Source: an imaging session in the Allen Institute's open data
# A skipped image leaves a still mouse's visual cortex more active than a repeated one

A picture flashed at a mouse is expected to add activity to its primary visual cortex. In this mouse, one more showing of a familiar picture did so only briefly. A trough followed most flashes, and many cells that would have become active on the blank screen were held back. When the mouse sat still, the cortex was more active if one flash was left out, though minutes of blank screen had no such effect. When the mouse fidgeted, the difference disappeared.

Two things made this visible. The mouse almost never ran, and the calcium indicator was fast enough to separate the start of a quarter-second flash from its end. The same speed exposed a step in the tissue, where cells only 40 µm apart in depth answered the same picture with different timing.

## The circuit and the experiment

Primary visual cortex receives the eye's signals through the thalamus, mainly in layer 4. Layer 4 drives layers 2 and 3 above it, which send their output to other cortical areas and down to layer 5. Inhibitory neurons shape every stage, and layer 1, at the surface, contains almost no other kind.

This Allen Institute session followed 2,360 neurons in one 16-week-old female mouse. They lay in eight planes, 42 to 332 µm deep, in a column 400 µm wide, each imaged 9.5 times a second. Excitatory and inhibitory neurons alike carried the indicator jGCaMP8s, tethered to ribosomes to concentrate it in cell bodies. The two classes cannot be told apart here, but most cells should be excitatory. Activity is given as ΔF/F, the percentage rise of fluorescence above a cell's baseline.

For an hour, one of eight natural images from the training set appeared for 0.25 s every 0.75 s, with grey in between. It repeated several times and then changed, and a prompt lick after a change earned water. There were 312 changes and 198 omitted flashes. "Repeat" below means the fifth or a later showing, unless stated otherwise. The mouse ran for only 0.5% of the hour, so "moving" means short shuffles of the wheel, usually with licking.

## A repeat lowers more cells than it raises

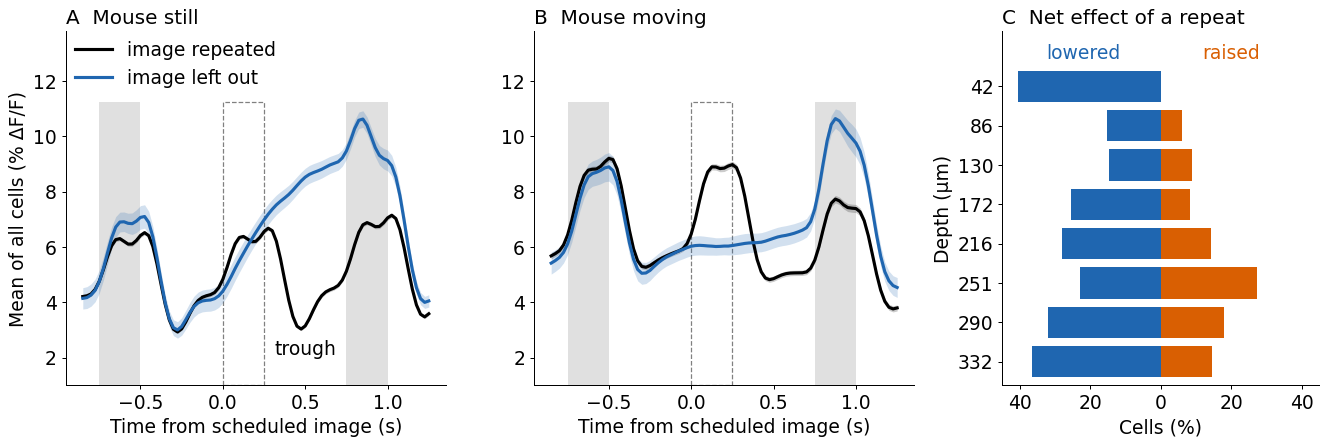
*A, B: mean activity with and without the scheduled image (dashed box); shaded bars are neighbouring flashes. C: cells whose activity over one flash cycle is lower or higher with the image than without it, over the whole hour.*

An omission shows what each cell would have done had the image not come. By that standard, over the whole 0.75 s cycle, a repeat lowered activity in 26% of cells and raised it in 15%. Lowered cells outnumbered raised ones in every plane but one, at 251 µm. In layer 1, 13 of 32 cells were lowered and none was raised. Suppression was not confined to unresponsive neurons: 61% of the lowered cells were briefly excited by at least one image.

The balance depended on what the mouse was doing. In stillness the column averaged 5.1% ΔF/F after a repeat and 7.7% after an omission. The difference held for all eight images, and early, midway and late in the hour. During movement the two values were 6.6% and 6.3%, which are indistinguishable.

The flashes did not push the column below rest. Activity on the long grey screen before the task was also about 5%, and after the task it settled at 3%, down from 8% in the last minutes of flashes. Slow drift makes these comparisons approximate, but the rise on an omission was evidently a passing overshoot. A plausible reading is that the flash train builds up both excitability and inhibition, and each flash renews the inhibition that keeps the excitability in check. The next two findings may be the two sides of that balance.

## Deep cells dip together after the image ends

About 0.2 s after the image disappeared, activity fell into a trough roughly 0.1 s wide and then rebounded. The trough was present in 18 to 40% of cells in each plane down to 251 µm, in 58% at 290 µm and in 80% at 332 µm. In the deepest plane it was as large as the visual response itself. Activity peaked 3.8% ΔF/F above the level before the flash and then sank 4.1% below it.

Fatigue after firing cannot explain this, because 72 of the 73 deep cells that no image excited also dipped. Stray light from surrounding tissue cannot explain it fully either. The deep trough was present in raw fluorescence, and about half of it survived subtracting the entire surrounding signal.

Movement halved the trough in the two deepest planes, from 3.0% to 1.6% ΔF/F below the grey periods on either side, and it was back to full size within 2 to 5 s of the mouse settling. Yet the cells that no image excited dipped just as far during movement, so the stronger visual responses of a moving mouse may partly hide the trough. In stillness it had the same size whether the mouse was working or had abandoned the task. It therefore followed the animal's state from second to second, not its interest in reward.

Electrical recordings offer a possible mechanism. The end of a visual stimulus often triggers large hyperpolarisations at 3 to 6 Hz in mouse visual cortex (Einstein et al., 2017). This rhythm resembles human alpha and is abolished or reduced by movement (Senzai et al., 2019). The trough may be its first silent phase, and after a change the deepest cells did dip twice, about a quarter of a second apart. This is an inference, since imaging at this rate cannot follow such a rhythm well and cannot separate added inhibition from withdrawn thalamic drive.

## One cell in nine climbs steeply on the grey screen

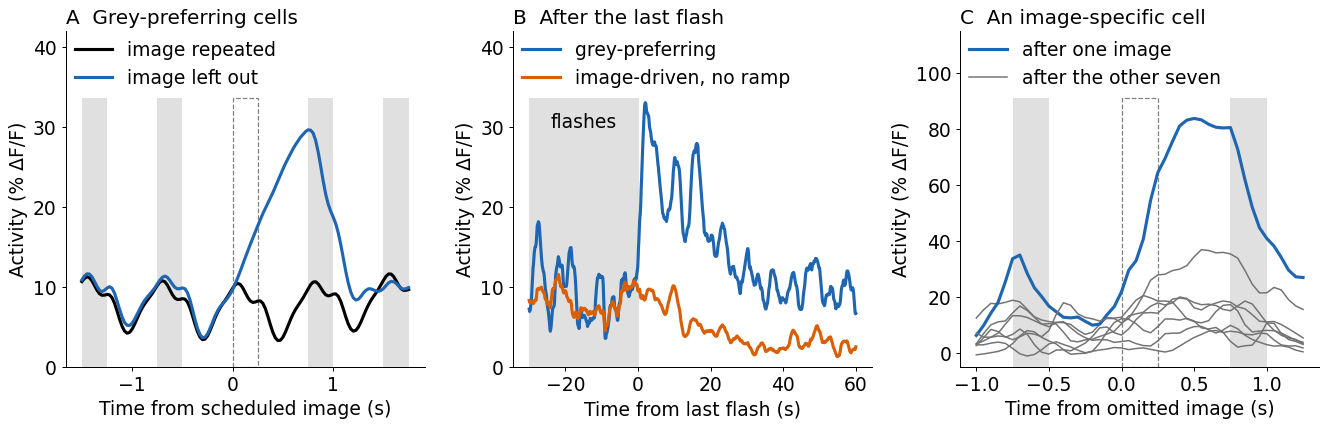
*A: grey-preferring cells, shown on omissions not used to pick them. B: the end of the task. C: the strongest example of an image-specific cell, at 251 µm.*

When a flash was omitted, 32% of cells increased their activity and 6% decreased it. In 265 cells, 11% of the population, the rise exceeded 10% ΔF/F, and it averaged about 20%. These grey-preferring cells began climbing after a flash and were cut off by the next one. An omission let the climb continue, and in stillness they supplied two-thirds of the column's extra activity. Movement halved their rise, and it removed the weaker rise in the rest of the population altogether. They preferred grey only to the average repeat: three-quarters were also driven by some image, and nearly half reached a higher level when their best image appeared as a change.

Such ramps are best known in VIP interneurons, a class of inhibitory cell, during this same task (Garrett et al., 2020). But VIP cells make up a few per cent of neurons at most and are concentrated near the surface, whereas 210 of these 265 cells lay at 216 µm or deeper, where they were one cell in seven. Many are therefore probably excitatory.

Do they signal a violated expectation? The end of the task argues for something slower. After the last flash, with the mouse motionless, they rose from about 10% to 34% ΔF/F within 3 s. They were still at twice their earlier level 10 to 20 s later and took about half a minute to settle. This happened only once, but 88% of the group took part. It looks like a rebound from prolonged suppression, in line with spike recordings in which visual cortex ramps smoothly through omissions (Nitzan and Buzsáki, 2025).

One observation goes against that reading. In stillness the climb steepened around the moment the image was due, from 16 to 37% ΔF/F per second. That could reflect learned timing, or release from a second, weaker trough. The interval never varied, so this session cannot decide.

The grey period also carried a trace of the last picture. At the end of an omission, about a second after the image had vanished, the population identified it on 60% of held-out trials, against 13% by chance. Lingering calcium probably contributes, but cells that no repeated image excited still reached 30 to 40%. About 6% of all cells were image-selective at this late time, and only a quarter of them favoured the image that drove them best on screen. Accuracy fell steadily through the omission, with no revival when the image was due. My guess is that this is an after-effect, something like an afterimage, rather than a prediction.

## A fast band marks the start and end of each flash

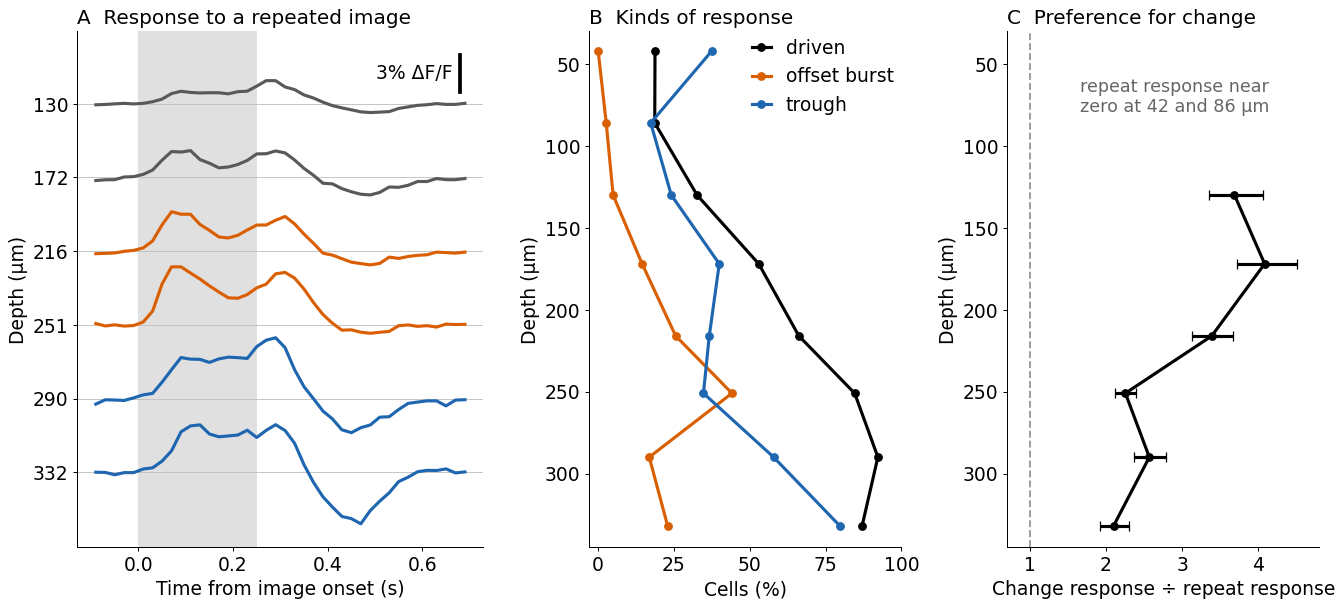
*A: mean response by depth; shading marks the image. B: cells driven by at least one image, bursting at its offset, or dipping afterwards. C: response to a change relative to a repeat, with 95% intervals.*

Responsiveness rose steeply with depth. Counting responses above about 3% ΔF/F, at least one repeated image drove 19% of cells in the top two planes, 33% at 130 µm, 85% at 251 µm and 92% at 290 µm. The gradient remained among cells with equal measurement noise, and a similar one is known for gratings (O'Herron et al., 2020).

Timing did not follow that gradient. The response reached half its early peak after 41 to 44 ms in the planes from 172 to 251 µm. It took 52 ms at 130 µm, 59 ms at 290 µm and 72 ms at 332 µm. The differences between planes are more certain than the absolute values. Among strongly driven cells, 65% at 251 µm reached half their peak within 60 ms, but only 26% did so one plane deeper.

Cells at 251 µm also marked the end of the picture. There, 44% gave a burst just after at least one image went off, compared with 17% at 290 µm and 5% at 130 µm. It was usually an image whose onset had not excited them, so a cell marked the start of some pictures and the end of others. The deeper cells more often built up or held their activity through the flash and then fell into the trough. The planes are scanned in sequence, and the times allow for this. Errors of 10 to 15 ms between planes remain possible, too little to explain the lag at 332 µm or the different shapes of the responses.

Fast responses to both onset and offset are what direct thalamic input would produce. The band around 251 µm may thus be the top of layer 4 and the adjoining layer 3, with the slower cells beneath relying more on input from within the cortex. That assignment is a guess. The band is shallower than layer 4 is usually placed, and no marker identified the layers.

## Most cells respond, but few respond strongly on any one flash

In all, 66% of cells were driven by at least one repeated image, typically by two or three of the eight. For a given image, the most responsive tenth of the cells supplied 59% of the summed increase in activity. At least one image pushed 23% of cells below their level on the preceding grey, and 6% showed only this kind of response.

Large responses were rare. The median cell produced five clear calcium events a minute, meaning peaks at least four times its noise, or above about 45% ΔF/F. A typical event reached 60% ΔF/F and fell by half within 0.1 to 0.2 s. Rates ranged from about one a minute near the surface to eight at 251 µm. Only 5% of cells had an event on a given repeat, and 9% on a change. Even its best image drew an event from the median driven cell on just 14% of repeats.

These rates are lower bounds on firing. On flashes without a clear event, 80% of driven cells still responded on average to their best image. Single flashes identified the image more than 99% of the time, and 97% of the time with the clear events left out. The column thus carries a picture in a few large responses and many small ones, probably bursts and sparser spikes from the same tuned cells. The extra events after a change need not mean that new cells join in, since enlarging every response would also lift more of them above the noise.

## Adaptation takes one flash and grows toward the surface

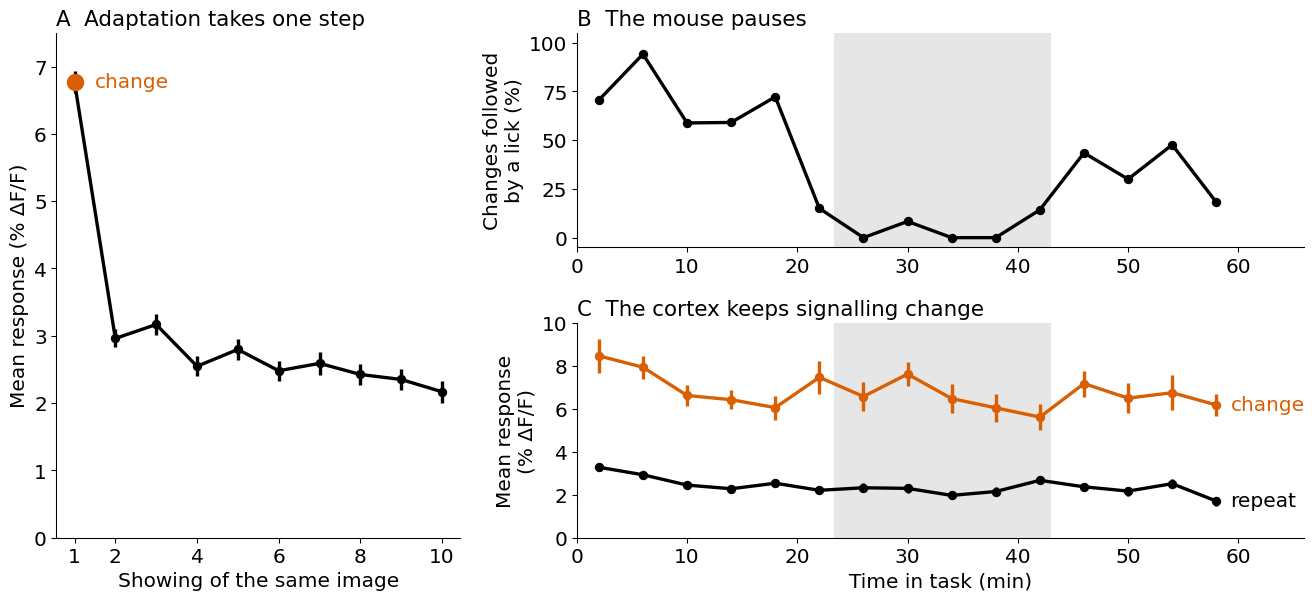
*A: mean response to successive showings of an image. B, C: licking and cortical responses over the hour; shading marks the mouse's pause.*

The mean response was 6.8% ΔF/F to a changed image, 3.0% to its second showing and 2.3% from the ninth onward. About 85% of the decline thus came in one step. Changes were preferred by 56% of cells, while only six cells preferred repeats.

The preference differed by depth, as panel C of the depth figure shows. A change evoked 2.1 to 2.6 times the repeat response at 251 to 332 µm, and 3.7 to 4.1 times at 130 to 172 µm. In the top two planes, repeats evoked almost nothing on average. The gradient persisted when the mouse was still, and among responses of matched strength. Upper-layer cells therefore report change more exclusively than the cells below them.

The memory behind this was specific and short. A cell's response to a new image was only 8% smaller when the previous image had also driven it, whereas repeating the same image cut the response by 46%. One omitted flash restored about a third of the loss in driven cells that did not ramp. A cell that simply tired would lose its response to both images alike, so the loss probably lies in its inputs. Depressing synapses can support this task in models (Hu et al., 2021). A further round of depression between layer 4 and the upper layers would explain the depth gradient, though a higher firing threshold or stronger inhibition there could too.

## The change signal outlasts the mouse's interest

The mouse earned only 40 rewards from 307 opportunities, but it did see the changes. While working, it licked within 1.5 s of 54% of changes, against 16% of repeats. Its median delay was 0.77 s, just beyond the 0.75 s limit, so about half of its answers came too late. From minute 23 to minute 43 it nearly stopped, answering 3 of 116 changes, and then it resumed.

The change signal barely registered the pause. The response was 7.0% ΔF/F during work and 6.4% during the pause, a difference within chance. The activity patterns seen during work identified all 116 new images in the pause. They separated changes from repeats with 89% accuracy, compared with 90% during work.

Within the working periods, answered changes evoked slightly larger responses than ignored ones, 7.4% against 6.5%. That gap shrank and was not reliable once the same images were compared. The mouse answered some images far more often than others, from 19% to 86%. Those it answered most tended to evoke larger responses, but eight images are too few to be sure. An influence of this column on choice remains possible, but the long pause probably arose downstream.

## What this column does

In this one session, the column behaved like two processes laid over each other. One carries the picture: it is quickest in a middle band, favours change more strongly toward the surface, and runs whether or not the mouse acts on it. The other fills the time between pictures with a trough and a rebound, is widespread in the deeper cells, and is most prominent in stillness. Pupil size was not available, so movement stands in for arousal, and the two cannot be separated. Whether a familiar image counted as exciting or suppressing this cortex depended on when one looked, at what depth, and whether the mouse had just moved.

